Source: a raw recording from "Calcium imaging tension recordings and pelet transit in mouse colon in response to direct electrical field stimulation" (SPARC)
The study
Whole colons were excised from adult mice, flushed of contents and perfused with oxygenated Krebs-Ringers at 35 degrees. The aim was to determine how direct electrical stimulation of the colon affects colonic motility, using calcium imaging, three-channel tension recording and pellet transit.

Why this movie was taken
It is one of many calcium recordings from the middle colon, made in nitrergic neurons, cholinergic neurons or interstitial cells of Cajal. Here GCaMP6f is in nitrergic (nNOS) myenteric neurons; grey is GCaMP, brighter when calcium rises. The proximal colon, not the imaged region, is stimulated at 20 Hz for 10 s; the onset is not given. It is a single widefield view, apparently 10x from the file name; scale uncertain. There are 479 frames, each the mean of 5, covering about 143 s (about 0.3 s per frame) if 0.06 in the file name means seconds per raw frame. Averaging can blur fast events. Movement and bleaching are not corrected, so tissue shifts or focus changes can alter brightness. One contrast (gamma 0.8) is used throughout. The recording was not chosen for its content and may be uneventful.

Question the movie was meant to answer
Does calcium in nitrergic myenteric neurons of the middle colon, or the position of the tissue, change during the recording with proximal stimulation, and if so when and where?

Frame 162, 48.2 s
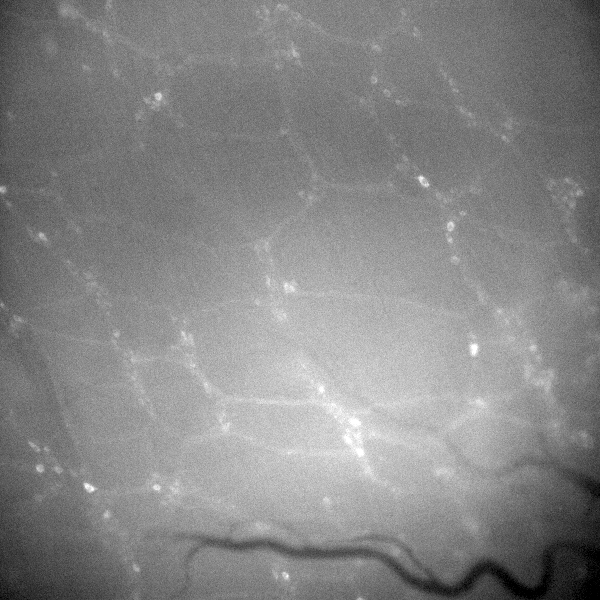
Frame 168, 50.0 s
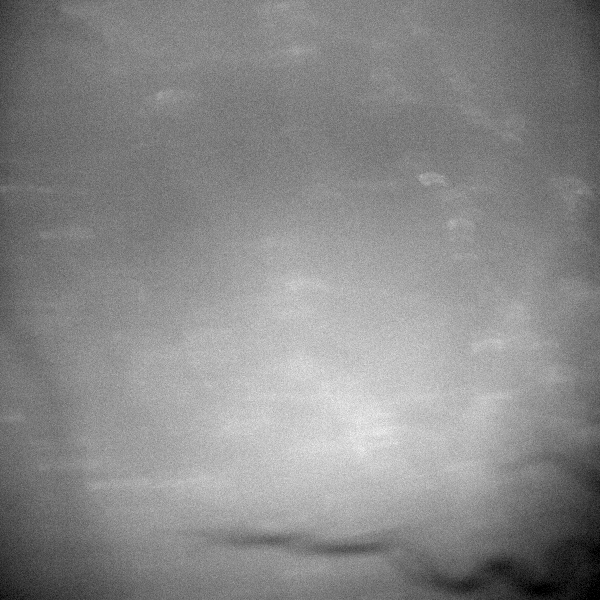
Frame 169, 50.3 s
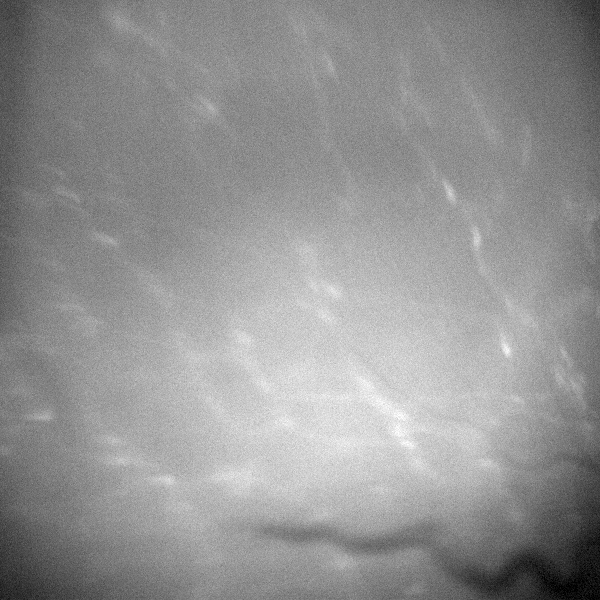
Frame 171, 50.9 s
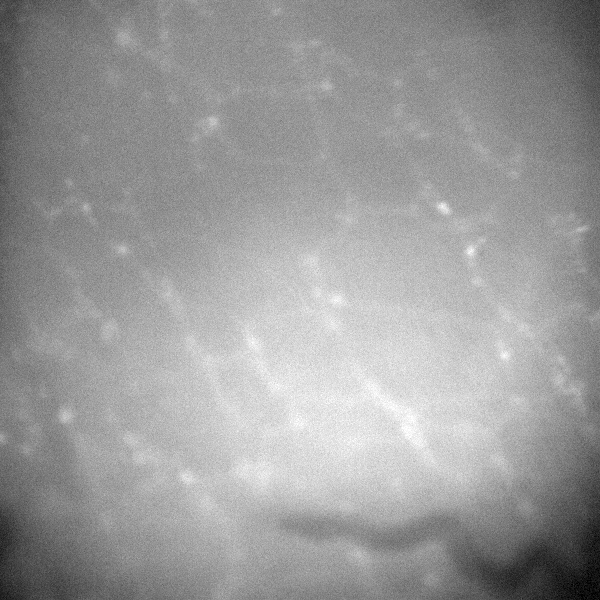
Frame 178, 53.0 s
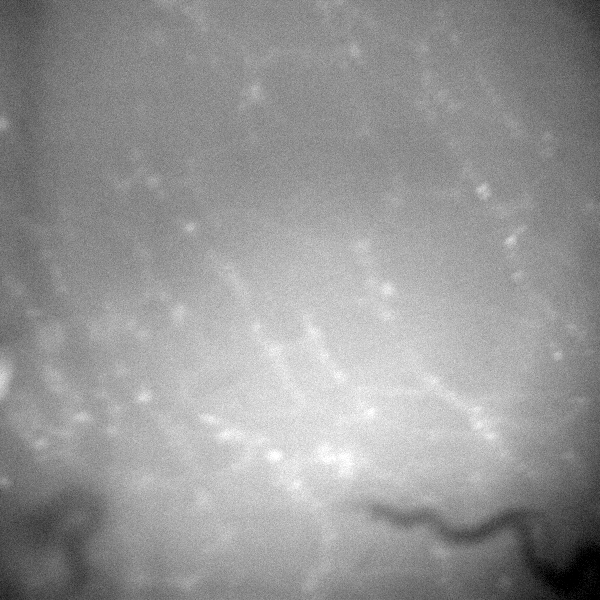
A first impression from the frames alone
A few nitrergic neurons keep high calcium after the plexus falls, one apparently past the probable end of stimulation. Seen: at 40.7 s this neuron is one of many bright cells. By 44.9, 48.2 and 48.8 s its neighbours and the linking tracts have faded while it stays conspicuously bright. It can probably be followed into the movement as the brightest compact spot in that region at 50.3 and 50.9 s, and by 53-55.6 s it no longer stands out. The plexus-wide step down at 48.7-49.3 s probably marks the end of the train, so this cell may outlast its input. Inference: it could be a sustained-firing class such as a descending interneuron, a cell with slow synaptic excitation, or a cell with weak calcium clearance or strong buffering. Nitric oxide output from such cells would extend beyond the general response.

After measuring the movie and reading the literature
A few gut neurons respond throughout the stimulus
When one end of a mouse colon was stimulated electrically, most nitric-oxide neurons further along lit up and then faded during the response, while about 8 of 132 sites kept more than half their brightness until near its end, the clearest one dropping as the stimulus probably stopped.

What could not be tested comes first. There is one train in this field, no electrical recording, no cell marker and no unclipped copy, so neither the cause of persistence nor its reproducibility in a given cell can be shown. The test of a shared switch-off came out against it.

What is seen is that stimulating the proximal colon lights up nitrergic neurons across this field, and most then fade during the response. Nine of 133 measured spots, or eight distinct sites, keep more than half their peak to frames 158-162, against about 0.2 expected from noise alone. The most extreme is the cell the first reader picked, the lower of a pair: it keeps 75% of its peak in pixels that never saturate, while the median spot keeps 17% and its touching partner is back at rest by frame 150. Other sites named by the first reader are among the nine.

Could the movie's processing have made this? Averaging five raw frames blurs about a quarter of a second, too little to make a ten-second difference between adjacent cells, though it could hide bursts. Display clipping flattens the cell's centre, but unsaturated pixels still show persistence, and removing the gamma correction changes nothing material. The contraction at frame 168 cuts off the clean record.

Did the cell outlast its input? The probable source paper used 20 frames a second and a train from 30 to 40 s, which places the train's end at the small plexus-wide step near frame 163. The target starts to fall at frame 162-163. It still holds about a third of its response at 167 and stays above rest for some three seconds, so slow decay or brief after-activity is not excluded. The bright spot in the blurred frames is probably this cell. The other persistent spots do not share a clear release: together they turn down near frame 160, before the step.

The best reading is a graded spread in run-down, with this cell at the resistant end. The ratios form a continuous tail, so no separate class is shown. Cells that hold late are visible in both other nitrergic movies and are commoner in two cholinergic ones, so the behaviour is not special to nitrergic neurons.

The nearest paper opened, PMC11937701, reports the near-universal nitrergic response and, during contractions, short and long 'on' cells; PMC4639702 describes sustained nitrergic activity in motor complexes. What is left as new is the spread within the train: modest, and a case of known diversity. Repeated trains in one still, unclipped field would test it.

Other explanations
1. Cell outlasting its input (after-discharge, slow synaptic excitation). For: about a third of its response remains at frame 167, when faded cells are at rest, and it stays above rest for about 3 s; the lone cell in 21_0216 is still above rest at 168. Against: the target begins to fall at 162, not after the step. About 12%.
2. Weak clearance or strong buffering. For: would leave such a residual. Against: it should not hold and then drop near the train's end. Post-step/late ratios among seven leading persistent spots span 0.30-0.89, target 0.59 (excluding one in a saturated ganglion), so clearance may well vary. About 13%, possibly contributing.
3. Clipping, resting level, focus, drift or noise. For: clipping is heavy; noise can create a single weak case. Against: unsaturated pixels, gamma check, noise simulation and adjacent partner. Under 5%.
4. A fixed cell class (descending interneuron, or the paper's 'long on' type). For: sustained nitrergic responses are known in motor complexes. Against: ratios form a continuous tail with no second peak (histogram); the target no longer stands out during the contraction. No marker or morphology; cannot be decided here.

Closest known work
Nearest: PMC11937701 (opened, passages): same tissue, cells, stimulus and probably dataset; near-universal nitrergic response to proximal EFS, and short/long 'on' subtypes during contractions. Left as new: the spread in how far single nitrergic cells hold up within the train.
PMC4639702 (opened, passages): nNOS-GCaMP3 mouse colon; some nitrergic neurons show long sustained trains of calcium transients from the start of a motor complex, called a likely interneuron subclass. Differs: spontaneous complex, not an EFS train.
PMC5816811 (opened, passages): mouse ileum, 20 pulses at 20 Hz on a local tract. Differs: 1 s train, imaging at 1 Hz, all neurons.
PMC9232139 (not opened, abstract opening only): slow EPSPs and calcium imaging; a lead.

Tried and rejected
- Common release of all persistent cells at the train's end: tested and not supported (break 160 against 164); claim narrowed to the target.
- Outlasting the stimulus as main account: not favoured, since the target's fall begins by frame 162-163, though a residual remains.
- Noise, gamma, resting level, saturation as explanations: tested, insufficient.
- Normalising to the ring cell through the blur: ratio 1.58 at frame 162, 0.75 at 170, 0.55 at 230; dropped because blur probably merges the ring cell with neighbours. Taken at face value it says the target no longer stands out by frame 170.
- First tracking of 20_0923 kept no cells; redone with moderate correlation, median 0.52.
- Spot (358,452), in a saturated ganglion, is not trusted.
- Kit movie as a timing check: unusable because of oscillation.
- Not possible here: repeat trains in this field, electrical recording, cell markers, unclipped data.

